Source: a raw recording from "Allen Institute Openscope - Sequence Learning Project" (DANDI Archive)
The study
Head-fixed mice on a running wheel passively watch three 2 s natural movie clips (A, B, C) while two-photon microscopy images four visual cortical areas at two depths each. Sessions before and after A-B-C training ask whether neurons come to predict a learned sequence.

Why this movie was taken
One of many recordings, not chosen for its content; a random-order session with no earlier training on record. Male mouse 703100, 133 days old, Cux2-CreERT2;Camk2a-tTA;Ai93(GCaMP6f), lateromedial visual cortex (LM), 260 µm deep, 43 min into the session. GCaMP6f in upper-layer excitatory neurons brightens when a cell fires. Left: fluorescence. Right: dF/F against each pixel's median in this clip, 0% black to +79% white; flickering speckle is noise. 142 frames, 0-59.26 s, about 0.42 s apart, each averaging 4 raw frames; 1.19 µm pixels; motion-corrected, cropped, shrunk, smoothed. Stimuli back to back from -1.2 s, one every 2 s (g = grey screen): A C A B g g B g g B A g C A C A B g C C A B B B A B C C g B C. Running 12-53 cm/s throughout (3 s means), lowest at about 36-42 s, fastest after 45 s.

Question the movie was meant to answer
Which cells, if any, change brightness, when, and is there any relation to the clips, grey screen or running?

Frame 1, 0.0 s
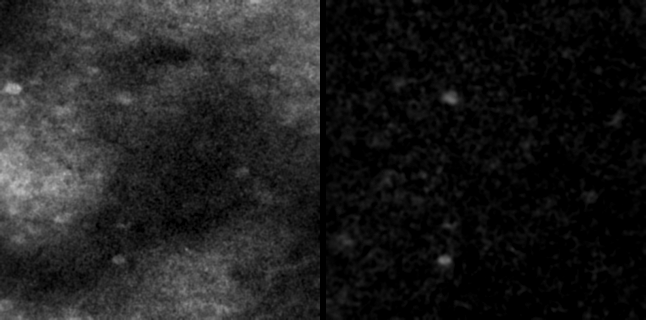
The tissue is a sheet of excitatory neurons in upper-layer LM, a higher visual area that receives input from primary visual cortex. When one of these cells fires, calcium enters through voltage-gated channels and binds GCaMP6f. The reporter brightens quickly and fades over some hundreds of milliseconds, so a burst should last about one to a few frames here, and single spikes will often be missed. In other recordings, upper-layer neurons fire sparsely and selectively, and running changes the gain of many of them. The random order of clips and grey lets us ask whether a cell follows a particular clip, grey or locomotion. With no trained sequence on record, a response here cannot be taken as learned prediction.

Clip A has been playing for 1.2 s and the mouse is running. Most of the population is near its baseline, but two compact, soma-sized cells, one in the upper left-centre of the field and one below it, stand clearly above their own medians, so both have probably fired recently. A third, to the right, is only faintly raised. The bright soma at the left edge shows no dF/F rise, so its brightness reflects high resting fluorescence, not a current burst. The broad dark region is probably shadowed by overlying vessels, where weak activity would be harder to detect. One frame cannot link either active cell to clip A.

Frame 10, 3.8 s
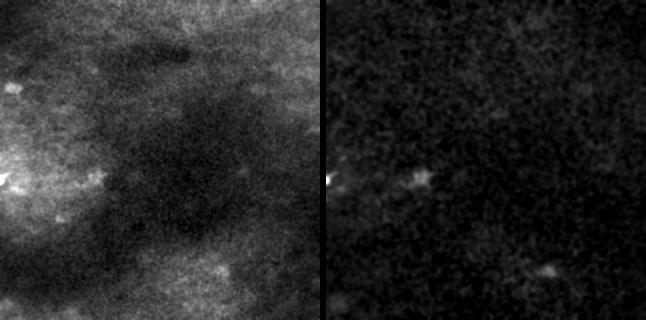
The network is firing sparsely, in brief bursts passed from cell to cell. The strongest comes from a left-centre soma that is off at 0.0 s, already bright by 0.4 s, strongest around 0.8 s and nearly back to baseline by 3.4 s. That long tail suggests a burst of several spikes whose calcium takes time to clear. It starts about 1.6 s into A, before C begins at 0.8 s, so late A or spontaneous firing could have driven it, but C is unlikely to have triggered it. A thin neurite beside it lights up only at 0.4 and 0.8 s; it may belong to this cell, but no continuous link is visible. An upper-centre neuron rises briefly at 1.3 s, 0.5 s into C.

The resting-bright soma at the left edge jumps by 2.1 s, 1.3 s into C, then decays into A, so it is a responsive neuron. During the second A, branching processes and then a soma cut by the left edge brighten, with an irregular cell nearby, probably amid raised neuropil activity. The two cells active at 0.0 s are quiet at 3.8 s, about 1 s into A again, which weakens a reliable A response. A lower-right cell brightens in both C and A, arguing against strict selectivity.

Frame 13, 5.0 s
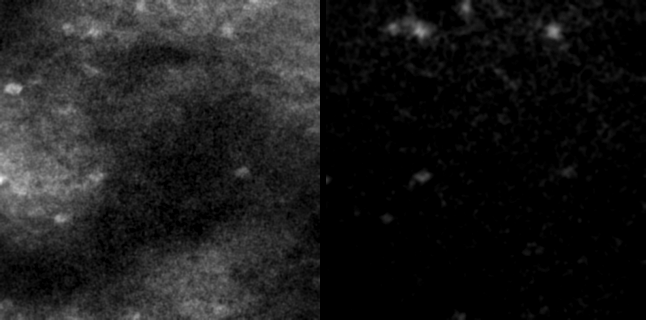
The active set turns over almost completely within about a second. The soma cut by the left edge stays bright until 4.2 s, then fades almost to its own baseline by 5.0 s, consistent with calcium clearing after firing stops. The irregular cell falls sharply by 4.2 s but stays weakly raised, perhaps with a little new firing. The lower-right cell is already silent by 4.2 s, and other cells take brief turns, including a pair near the top at 4.2 s and a few lower cells at 4.6 s.

At 5.0 s several somata along the top brighten together: two neighbours toward the left, one at the edge and one on the right. Clip B began at 4.8 s, so a fast onset response is possible, but late-A firing or chance could also explain it. The diffuse signal drops, most completely in the lower field, probably as neuropil activity subsides. A small focus shift in this running mouse could contribute to both changes, so B's return is the test.

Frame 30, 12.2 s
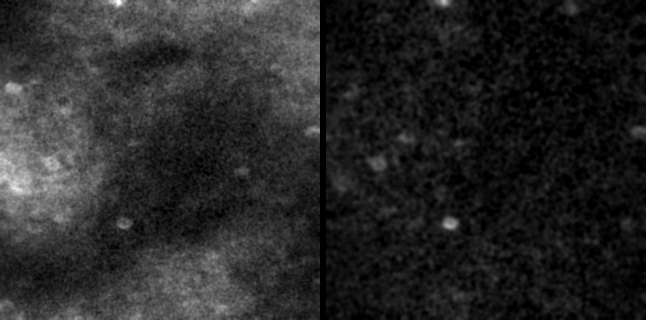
LM keeps firing without a clip: a burst as strong as any so far falls in the first grey period (from 6.8 s). The lower-right neuron that was briefly active in C (1.3 s) and A (3.8 s) is off at 6.3 s, active at 7.6 s, at its brightest from 8.0 to 8.8 s and silent by 10.9 s. The sustained peak suggests repeated spikes, not one. Its branching thin processes are clearest at 8.0 s and fade while the soma stays bright, probably because small dendrites clear calcium faster. Its earlier firing in clips argues against a pure grey response.

A lower left-edge soma goes from baseline at 6.7 s to bright at 7.1 s, 0.3 s after B gives way to grey, with a thin process nearby. It fires again late in the second grey (10.5 s) and fades as B returns, so clip offset or grey may drive it. Three upper-left somata brighten together around 9 s.

B's return does not support the proposed onset response: the top somata active at 5.0 s are quiet at 10.9 s, and the right-centre cell, active around 6 s, is quiet at 12.2 s. Instead, a lower left-centre soma lights as a ring, as expected when GCaMP is excluded from the nucleus. Diffuse signal rises across the field as B replaces grey, probably because visual input drives the neuropil.

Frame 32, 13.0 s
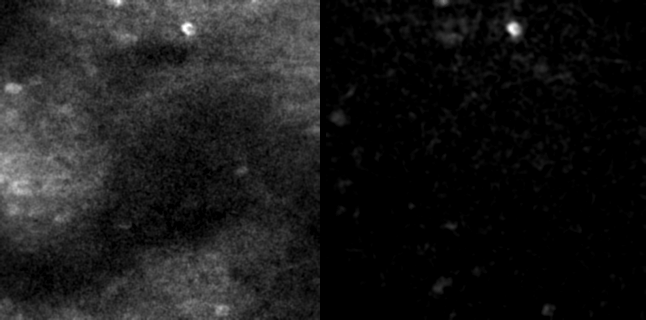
One top-centre neuron has probably just fired a strong burst: it is at baseline at 12.6 s and among the brightest cells at 13.0 s. The signal forms a ring around a darker centre, as in a soma with an indicator-free nucleus. Grey replaced B at 12.8 s, so an offset response would have to be fast; late-B firing or a spontaneous burst fits equally well. The same neuron was raised at 4.2 s, late in A, so it is not active only at grey onset. The lower-right and lower left-edge neurons of the first grey are still quiet or near baseline, but it is too early to compare.

The cells active in late B are falling silent. The lower left-centre soma fades over two frames to a faint crescent, and its weaker neighbours to the upper left are already dim by 12.6 s, as calcium clearance predicts. A lower-centre soma is faintly raised at 12.6 s, 1.8 s into B. The diffuse signal drops around the switch, most in the lower field, probably because the neuropil is losing its visual drive, although a small focus shift cannot be excluded.

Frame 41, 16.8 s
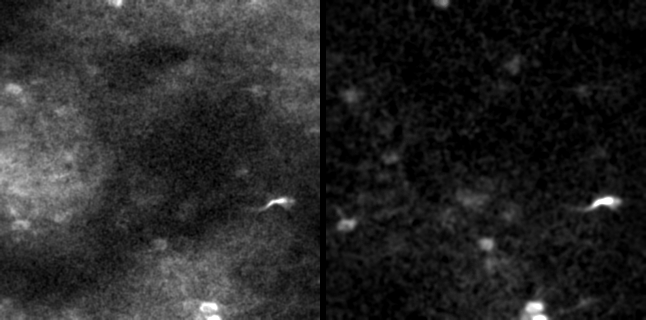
LM keeps bursting through 4 s of grey, with cells taking turns. The lower left-edge soma that fired 0.3 s into the first grey is bright again by 13.4 s, 0.6 s after this switch. It holds most of its brightness until 15.6 s and is back near baseline by 16.8 s, as B starts. A plateau of over 2 s is too long for GCaMP6f decay alone, so it probably keeps spiking through grey; grey or clip-offset drive gains support. The top-centre neuron stays bright at 13.4 s, dims by 14.3 s and is silent by 15.1 s.

A tapering process on the right, probably a dendrite, lights along its length at 15.6 s and is much brighter at 16.0 and 16.8 s. Repeated back-propagating spikes or a local dendritic calcium event could sustain this; its soma is not identifiable. At the lower edge, one soma is bright by 16.0 s and a neighbour joins by 16.8 s. B is only starting then, so these cells and the process were recruited during grey.

The neuron bright at 8.4 s shows no burst at 14.3 s, weakening a B-offset response in that cell. Diffuse signal falls for about a second after the clip ends and recovers during the second grey; a blurred central patch of neuropil, or an out-of-focus cell, brightens by 16.4 s.

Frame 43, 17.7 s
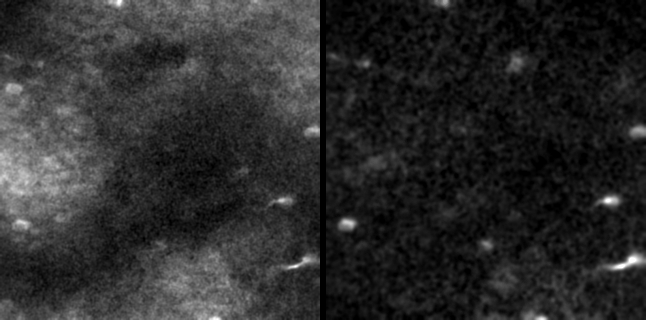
LM starts clip B with another handover between cells. A lower-right neuron at baseline at 16.8 s shows a bright soma and tapering process by 17.2 s. By 17.7 s its soma is brighter while the far end of the process dims, probably because continued spiking loads the cell body and thin dendrites clear calcium faster. A lower-left soma, already raised as B began, peaks at 17.2 s, and a right-edge soma appears only at 17.7 s. These times allow a B response, but not yet a repeatable one: the top somata active at 5.0 s again show no comparable joint burst.

The process active through grey loses its thin end first, leaving a compact bright body, so its thick end may be the soma I called unidentifiable. At the lower edge, the upper of the two bursting cells almost vanishes within one frame. That is abrupt for calcium clearance alone, so a focus shift may contribute.

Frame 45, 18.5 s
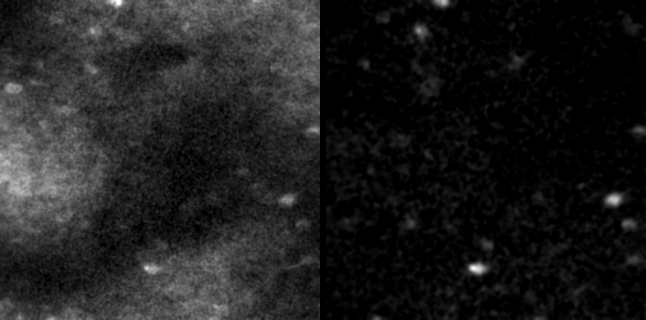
As clip B nears its end, the active group turns over again. The lower-right neuron that fired early in B stops, its soma and dendrite dimming together by 18.1 s and nearly gone by 18.5 s. The lower-left soma falls steeply within one frame, while the right-edge soma holds until 18.1 s before fading. Calcium clearance explains the gradual losses; the abrupt one, along with a drop in diffuse signal at 18.5 s, leaves room for a focus shift.

A lower-centre soma goes from baseline at 18.1 s to the brightest cell at 18.5 s, 1.7 s into B. The same soma was faintly raised 1.8 s into the previous B, at 12.6 s. That is too late for an onset response but fits a feature late in the movie. An upper-left soma, one of those active from 5.0 s in the first B, appears at 18.1 s and persists, though at a different point in the clip.

The right-hand cell active since the grey period loses its last thin extension but keeps a rounded, bright body, strengthening the view that this is its soma. Firing that spans grey and B argues against strict selectivity for the clip.

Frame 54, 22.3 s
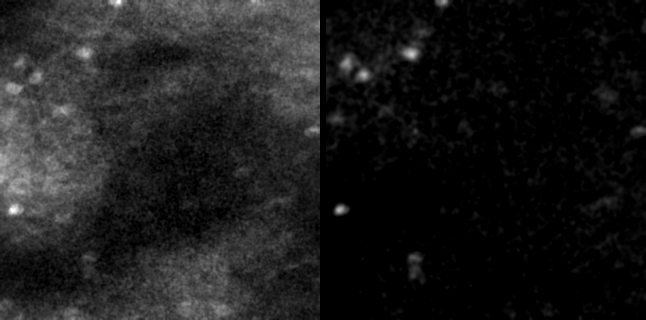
LM carries its sparse firing through clip A and into grey, where a group from the first grey fires again. Both cells that were bright in late B are near baseline by 19.3 s. A lower-edge cell has taken over by 18.9 s, just as A begins and too early to be a likely A response, and a left-centre soma joins 0.5 s into A. The lower-edge cell stays bright to 21.0 s and the left-centre cell peaks at 19.8 s, dims, then brightens slightly, so both probably keep firing rather than only clearing calcium. The left-edge soma active in the previous A shows no comparable burst, which weakens a reliable A response in that cell.

By 21.0 s, 0.2 s into grey, the right-edge soma that fired in B at 17.7 s is very bright. It was quiet at 20.6 s, so late-A firing or a fast offset response both fit. The lower left-edge soma of the two earlier grey periods starts to rise at 21.0 s and is strong by 22.3 s, its third grey period of three. By then three upper-left somata have also joined, the same three that brightened together around 9 s in the first grey. The lower-right neuron from the first grey stays quiet, so grey does not recruit every cell reliably. Diffuse signal falls again after the clip ends, probably as neuropil loses visual drive.

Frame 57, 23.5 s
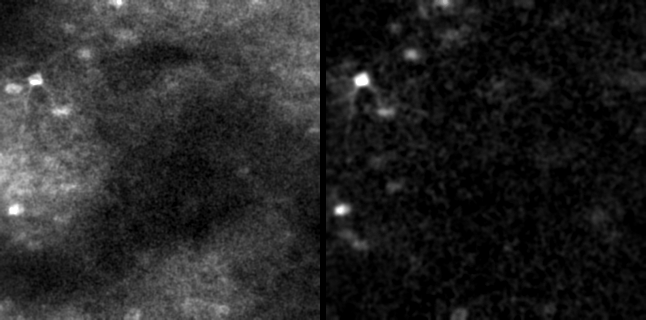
As clip C replaces grey at 22.8 s, one upper-left neuron moves from modest activity to a strong burst. It was already raised through late grey and at 23.1 s, then by 23.5 s it is the brightest cell, with two thin processes diverging from its soma. These are probably dendrites, with calcium brought in by back-propagating spikes. One seems to lead to a second soma that brightens at the same moment, but overlap in this plane cannot show a connection.

The lower left-edge soma fades almost completely by 23.1 s, then returns brighter at 23.5 s, as expected if it stopped and fired again. Both jumps lie 0.7 s into C, so C could have driven them, but both cells were active in grey, which argues against strict C selectivity. The neighbour left of the bursting cell fades steadily.

Diffuse signal recovers in the lower field, so neuropil drive or a focus shift may contribute. C returns at 26.8 s to test this.

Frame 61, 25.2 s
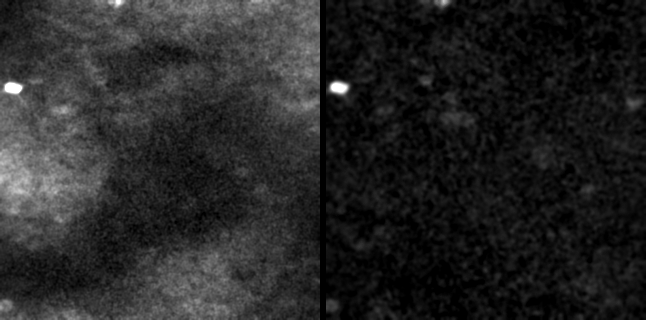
LM's strongest burst since C began comes from the left-edge neuron just left of the cell that dominated at 23.5 s. It is near its own baseline then, but by 24.0 s, 1.2 s into C, its soma and branching dendrites are very bright. The dendritic signal suggests repeated spikes, with back-propagation bringing calcium into the branches. Fine distal branches fade first, stumps near the soma remain at 24.8 s, and only the soma is left at 25.2 s, consistent with faster clearance in thin dendrites. This is the resting-bright soma that rose 1.3 s into the first C. Two rises at nearly the same point in the clip make C drive plausible.

The 23.5 s cell fades over the next second. The second soma to its lower right peaks at 24.0 s and fades, but the neighbour's dendrites pass beside it, so some signal may be theirs. The lower left-edge soma fades gradually by 25.2 s, as C gives way to A. A's onset brings only weak, diffuse signal and a few faint cells.

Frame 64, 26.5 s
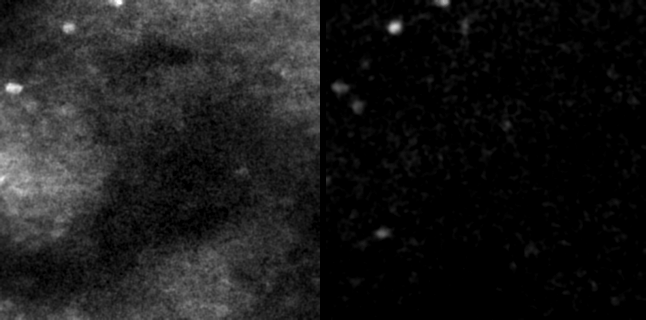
Late in clip A, LM hands over from the left-edge neuron to a few weakly active cells. The left-edge neuron's dF/F falls steeply by 25.6 s and continues down to a small residual at 26.5 s, as expected when a burst ends and calcium is cleared, perhaps with a few late spikes. Its raw fluorescence stays high while its dF/F is nearly gone, as expected of the resting-bright soma from the start. Having risen 1.2-1.3 s into both C clips so far, it meets its next test when C returns at 26.8 s.

An upper-left neuron, silent at 25.6 s, fires by 26.1 s and is brightest at 26.5 s. It also brightened late in the previous A, at 20.6 s, so a late-A feature is possible, although it has fired in B and grey as well. A small lower-left cell also strengthens, while one just below the left-edge neuron peaks at 26.1 s and fades. All appear over a second into A. The lower-edge cell active in the previous A shows no comparable burst, arguing against a reliable A response. Diffuse signal drops by 26.5 s, through neuropil or focus.

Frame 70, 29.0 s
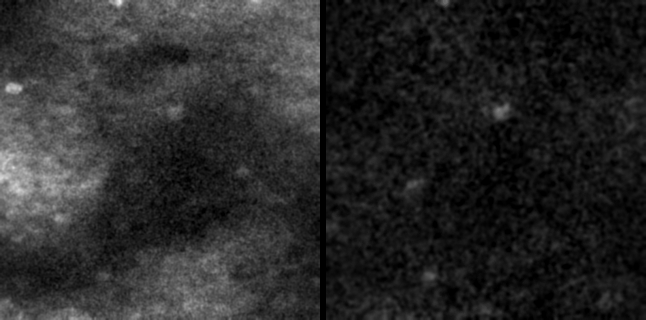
The left-edge neuron fails the C test. Through C (26.8-28.8 s) its soma shows only a faint residual dF/F, so its two earlier rises no longer look like a reliable C response. The upper-left neuron that dominated at 23.5 s does not burst again either.

LM instead uses other cells. An upper-centre neuron, silent in late A, brightens at 26.9 s and peaks at 27.3 s, 0.5 s into C, then drops nearly to baseline by 27.7 s. The same neuron rose 0.5 s into the first C, at 1.3 s, though not in the C at 22.8 s. Its fall is steep even for a brief burst, so focus may add to the loss, though a lower-edge soma stays bright through that frame and fades by 28.6 s. The upper-left neuron from late A fades smoothly, as calcium clearance predicts. By 28.6 s, late in C, almost no cell is active.

At 29.0 s, 0.2 s into A, the upper-centre neuron returns with two weaker cells. Firing soon after some switches suggests sensitivity to clip changes, or just chance. Diffuse signal rises field-wide, probably from neuropil drive or a focus shift, which could inflate these rises.

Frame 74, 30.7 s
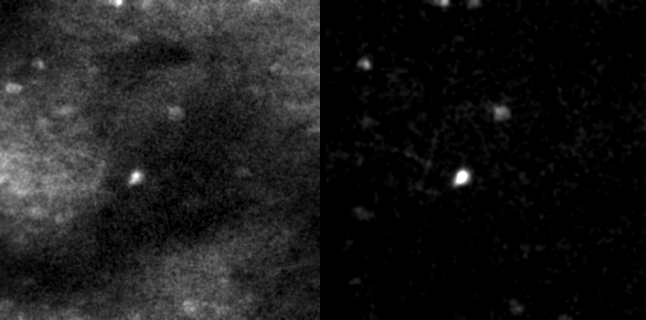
LM runs a strong relay of bursts through clip A. The upper-centre neuron, only weakly raised at 29.0 s, peaks at 29.4 s, 0.6 s into A, then fades to a low signal that persists to 30.7 s, suggesting a few late spikes. A burst this far above the diffuse signal is real firing, not the focus effect I considered. Its firing soon after both C and A began keeps switch sensitivity alive; B at 30.8 s tests it.

Two upper-right cells with short processes light up at 29.8 s; the brighter soma fades steeply by 30.3 s, the weaker is already lost, and both are gone by 30.7 s. The left-centre neuron of 0.4-0.8 s appears again at 29.8 s and stays very bright to 30.7 s, probably through repeated spikes. The same thin process pointing toward it brightens alongside and fades first, as its dendrite would, though a gap remains; their second joint appearance strengthens the link. Both bursts fall in the second half of A, 1.0 s into the clip here and about 1.6 s before, but the three As between them brought none, so A drive is possible and unreliable. Diffuse signal falls field-wide, through neuropil or focus.

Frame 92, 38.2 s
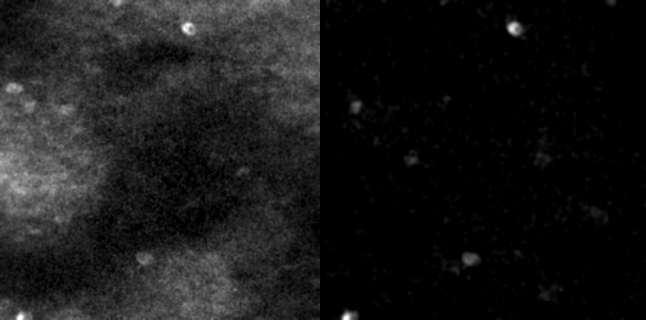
LM moves from broad firing in B to near silence in late grey, then restarts with other cells in C. By 31.1 s, 0.3 s into B, the upper-centre neuron is bright again beside a strong left-side soma, and an upper-left neuron follows, peaking 1.1 s into B. The upper-centre neuron stays silent through both following Cs, so its switch sensitivity looks unreliable. The left-centre neuron fades by 31.9 s as calcium clears.

The lower left-edge soma fires at 33.2 s, 0.4 s into grey, with a thin process nearby as at 7.6 s. It has now risen soon after all four clip-to-grey switches, good support for grey or clip-offset drive. It is off at 34.5 s and bursts at 35.7 s, 0.9 s into C, repeating the grey-then-C pattern of 22-24 s, then stays silent in the second C.

The top-centre neuron of 13.0 s is bright at 33.2 s, again just after B gives way to grey, but its return in C at 38.2 s argues against pure grey-onset tuning. Diffuse signal falls after the switch as it did at 13 s, and the central patch of 16.4 s reappears at 34.0 s. At 37.4 s, 0.6 s into the second C, a lower soma and one cut by the lower left edge burst strongly. Running slows late in this interval while 34.5 s was quieter, so activity does not simply follow speed.

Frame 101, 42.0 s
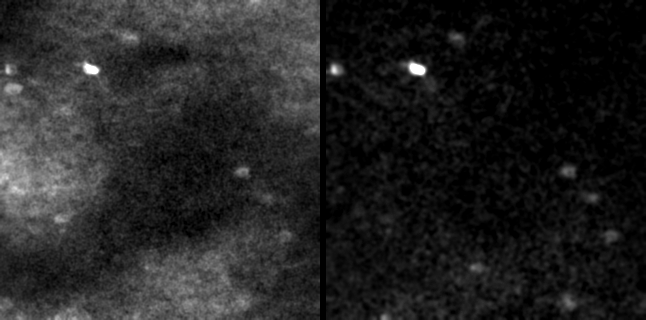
LM keeps firing in short bursts through this slowest stretch of running, so slowing does not silence it. The top-centre neuron dims as C ends, bursts again by 39.5 s, 0.7 s into A, and is nearly gone by 40.8 s. Its activity in grey, C and now A argues against tuning to any one of them.

Two neighbouring upper-right somata appear at 39.5 s and soon fade. They lie beside the pair active at 29.8 s but are different cells, so this is not a repeat of that A response. The right-centre soma that fired about 1 s into the first B brightens by 40.3 s, late in A, and fades but stays weakly raised; firing in A weakens B selectivity.

B begins with near silence at 41.2 s. By 41.6 s, 0.8 s into B, the upper-left neuron is in a very strong burst that is still saturated at 42.0 s, and a left-edge cell joins. This is the neuron that burst 0.7-1.1 s into the previous B, so it has repeated at the same point in the clip and B drive becomes plausible. It was silent in the first three Bs. B's repeat at 42.8 s tests it further. Diffuse signal rises at 39.5 and 42.0 s, so neuropil or focus may inflate weaker cells.

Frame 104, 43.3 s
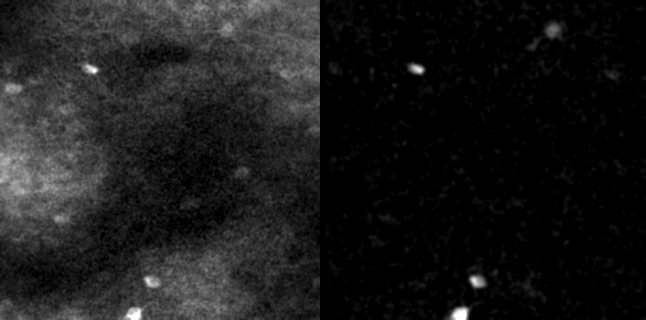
LM passes its activity from the upper-left neuron to lower cells around the switch from one B to the next (42.8 s). The upper-left neuron fades steadily but is still bright at 43.3 s, a long tail that fits slow clearance after a strong burst, perhaps with a few added spikes. The left-edge cell is nearly gone. Neither has fired again, but B is only 0.5 s old, and the upper-left neuron has twice started 0.7-0.8 s into B, so the repeat test is still open.

Two neighbouring lower-centre somata take turns. The upper one, the cell that fired 1.7 s into B at 18.5 s, is weakly raised at 42.4 s, 1.6 s into this B, so late-B drive gains support. The lower one is faint at 42.4 s and bright from 42.9 s, together with a lower-edge soma. That is very early for a response to the new B, so late-B or spontaneous firing is likelier.

One of the 39.5 s upper-right somata is raised at 42.9 s, in B, and nearly gone by 43.3 s, so it is not selective for A. A different soma nearer the top, one of those active at 5.0 s, rises over the same frames. Weaker cells and diffuse signal subside, through neuropil or focus.

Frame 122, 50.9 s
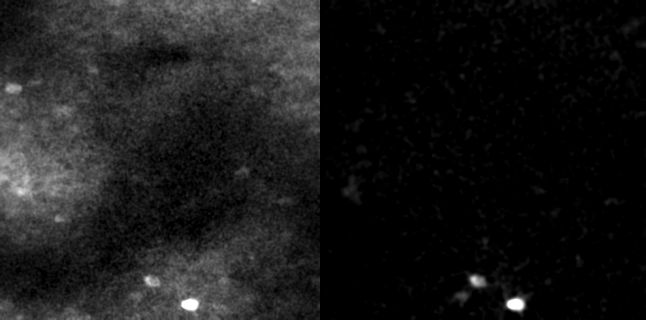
LM keeps passing brief bursts between cells as running reaches its fastest, and the population is nearly silent at 49.6 s, so speed does not set overall activity.

The repeats of B show a consistent time of firing in the upper-left neuron but a variable size. Its decay is interrupted by a small upturn at 43.7 s, 0.9 s into the second B; it bursts again at 45.8 s, 1.0 s into the third, and is only faint 0.8 s into the fourth. B probably drives it, but not equally each time. The right-centre soma of the first B also fires at 45.8 s, again 1.0 s into B, despite its firing in A.

The lower of the two lower-centre somata has now been bright just after three B clips ended (42.9, 47.1 and 50.9 s), starting each time before the switch, so late B is plausible. Its upper neighbour dominates at 44.6 s, 1.8 s into B, and rises again at 46.7 s, as it did late in three earlier Bs. An upper-right soma bursts at 46.7 s too.

During A, a left-edge neuron lights with branching dendrites at 48.3 s, suggesting back-propagating spikes. A different lower-edge soma bursts strongly by 50.4 s, 1.6 s into B, and stays bright as C begins.

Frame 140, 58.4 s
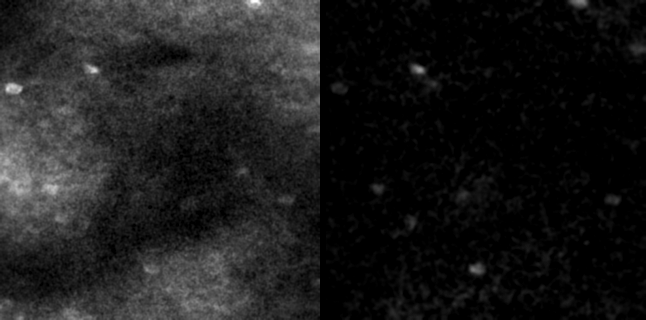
LM keeps passing bursts between cells through two Cs, falls nearly silent in grey at 55.9 s despite fast running, then restarts with other cells in B. The 50.9 s lower-edge soma dims by 52.1 s, while one cut by the lower edge takes over from 51.7 s, stays bright across both Cs and is joined at 53.4 s by a soma just above it. Having also fired at 42.9 s in B, it is not strictly C-selective. The lower and lower-left-edge somata of 37.4 s both fire again, at 52.5 and 53.0 s, around the switch from one C to a second, the same setting as before.

At 53.4 s the curved process on the right lights intensely. It is the one active from 15.6 s in grey, probably a proximal dendrite filled by back-propagating spikes. The right-centre soma bursts at 53.8 s, 1.0 s into C, so it has now fired in A, B and C and B selectivity looks unlikely.

The lower left-edge soma shows no clear burst in this grey, its first miss after a clip ends. Diffuse signal falls again and recovers with B, probably following visual drive to the neuropil, and the central patch returns from 56.7 s, late in grey. By 58.0 s, 1.2 s into B, the upper-left neuron bursts at its usual point, strengthening B drive. The upper lower-centre soma is raised at 58.4 s, repeating its late-B activity.

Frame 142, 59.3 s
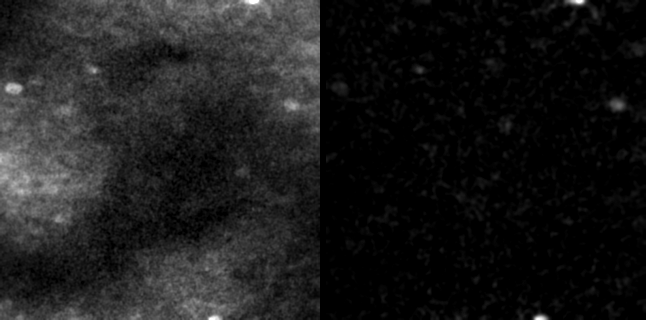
LM ends the recording as it began, with brief bursts passing between a few cells. As B gives way to C at 58.8 s, a right-hand soma goes from baseline to bright within one frame, then dims by 59.3 s. This is too early for a C response, so late B or spontaneous firing is likelier. The upper-left neuron and the upper lower-centre soma fade as calcium clears. The soma below the latter does not light after this B, which weakens that cell's late-B pattern.

By 59.3 s a soma cut by the lower edge is very bright. It lies well apart from the cell active through the two previous Cs and matches the one active from 15.6 s in grey, so it adds nothing to C drive. A top-edge soma disappears at 58.8 s and returns brighter; it may have fired again, but tissue shifts at the crop edge could contribute to both edge changes.

Over the minute, sparse bursting continues through clips, grey and changing speed, but its pattern is not random. Repeats of one stimulus recruit more similar sets of cells, at similar times, than different stimuli do. The clearest cases are the upper-left neuron about 1 s into later Bs and the lower left-edge soma in grey and in the C that follows it. Neither is perfectly reliable, and overall activity does not follow running speed.

